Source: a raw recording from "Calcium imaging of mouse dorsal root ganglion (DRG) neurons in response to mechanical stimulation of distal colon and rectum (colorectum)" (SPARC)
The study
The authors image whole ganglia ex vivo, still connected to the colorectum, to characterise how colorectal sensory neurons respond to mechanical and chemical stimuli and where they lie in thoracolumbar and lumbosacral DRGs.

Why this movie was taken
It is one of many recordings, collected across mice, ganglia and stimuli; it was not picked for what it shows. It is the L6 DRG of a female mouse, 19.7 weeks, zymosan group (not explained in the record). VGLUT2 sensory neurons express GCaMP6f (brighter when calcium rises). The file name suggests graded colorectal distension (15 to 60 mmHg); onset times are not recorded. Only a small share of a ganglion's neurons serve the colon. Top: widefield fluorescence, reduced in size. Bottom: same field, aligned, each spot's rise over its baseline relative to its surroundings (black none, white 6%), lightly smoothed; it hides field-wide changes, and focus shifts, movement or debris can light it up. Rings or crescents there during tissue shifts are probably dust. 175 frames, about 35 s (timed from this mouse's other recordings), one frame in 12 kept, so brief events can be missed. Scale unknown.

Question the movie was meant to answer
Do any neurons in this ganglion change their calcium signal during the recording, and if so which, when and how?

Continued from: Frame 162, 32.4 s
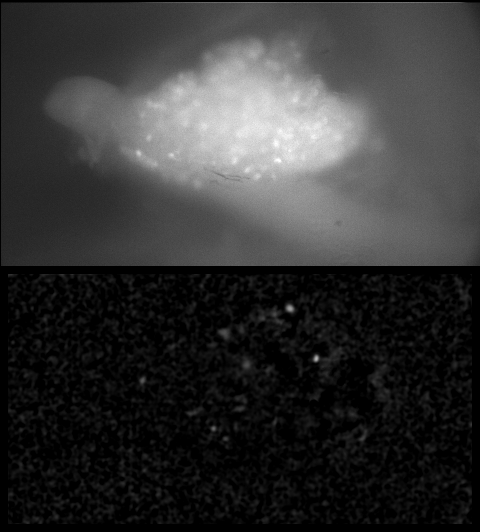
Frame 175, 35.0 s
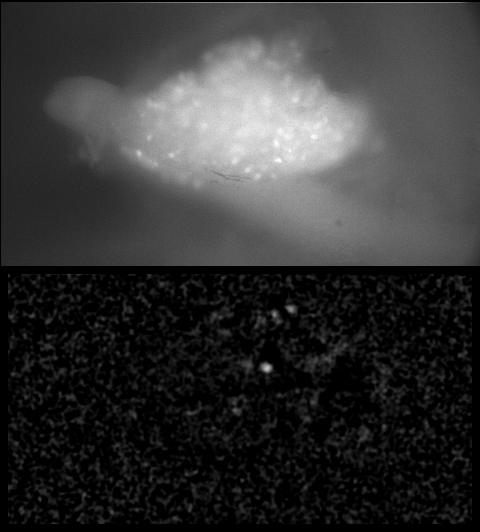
Two neurons brighten after the last distension step, when the tissue is almost still, which favours firing over focus change. The neuron beside the far-end patch jumps by about 5% between 32.4 and 33.4 s, dips at about 34.4 s and rises again by 34.6 s, while its surroundings stay flat. Its fast onsets and the dip between them fit brief bursts of spikes, each adding calcium that pumps then begin to remove. No pull accompanies them, so ongoing activity or an after-discharge is likely.

A second neuron, in the upper middle of the ganglion, climbs more slowly. Its soma-sized spot is faint at 33.2 s, distinct by 33.8 s and still strengthening at 35.0 s, a gain of about 4% in the raw fluorescence. It lies where the compact mid-ganglion spot appeared in the opening seconds. Low-rate firing would fit, but a slow drift in focus remains possible, and the recording ends before any decay.

The dark-gap soma keeps fading, from about 6% to 2%, as calcium clears.

Overall, several neurons probably changed their calcium. Only the dark-gap soma grew with successive probable pressure steps, and without a pressure record even that link is inferred.

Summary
The L6 ganglion holds sensory neurons, a minority of which supply the colorectum. From other work, gut stretch drives spikes that can invade the soma, where calcium enters through voltage-gated channels and GCaMP6f brightens; pumps then clear the calcium, usually within 1 to 2 s here [PMC6513768].

The ganglion was pulled aside four times, at about 5.4 to 10.3, 12.1 to 16.9, 18.5 to 23.5 and 25.0 to 30.0 s. These periods match a published protocol of four 5 s distension steps from 15 to 60 mmHg [PMC6513768], so they probably mark the stimulus. Each pull brightened the whole field by 1 to 2% and made groups of somata and a diffuse far-end patch appear and fade together, much of it optical.

Some neurons departed from that pattern. The dark-gap soma gained nothing in the first step, then about 4, 11 and 13%, climbing after the tissue had settled and fading over about two seconds. The tapered-end neuron rose before the first step, peaked at 8.2 s, and had later bursts near 22.5 and 32.5 s. The neuron beside the far-end patch rose during the steps and fired again at 33.4 s in still tissue. A far-end soma flashed at 1 s, and an upper-middle soma rose from 33.2 s.

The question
Yes, probably. The best distension-linked candidate is the dark-gap soma: its gain grew with successive steps, and it rose and decayed more slowly than the tissue moved. It stayed flat in another distension recording of this ganglion, which may be another focal layer, so its response is not confirmed. The mid-ganglion soma climbed to nearly 12% late in the second step and may be a second responder. The tapered-end neuron, the far-end flash at 1 s and the 33.4 s bursts changed in still surroundings without following the steps, so they probably reflect ongoing activity. Most rises shared by the group at each pull are probably movement. Pressure was not recorded and single spikes were not resolved, so thresholds cannot be assigned.

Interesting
1. The steps move the ganglion just when afferents should fire, so true responses and refocusing begin and end together. That much is fairly sure; that these pulls are the pressure steps is an inference. Gut contraction is less likely, since there are only four and the group's earlier bath contained nifedipine [PMC6513768]. A pressure trace saved with the images and a calcium-insensitive red marker would separate the two.

2. The dark-gap soma may be a high-threshold afferent, answering only stronger steps. Confidence is moderate for a calcium change and low for the class. Repeating the steps in shuffled order with fast volumetric imaging, then tracing from the colon, would test it.

3. Several neurons seem active without a matching step, as the tapered-end cell is in this ganglion's other recordings too. Zymosan might raise such firing, but that is a guess. Longer recordings without distension, compared between saline and zymosan mice, would show whether it does.

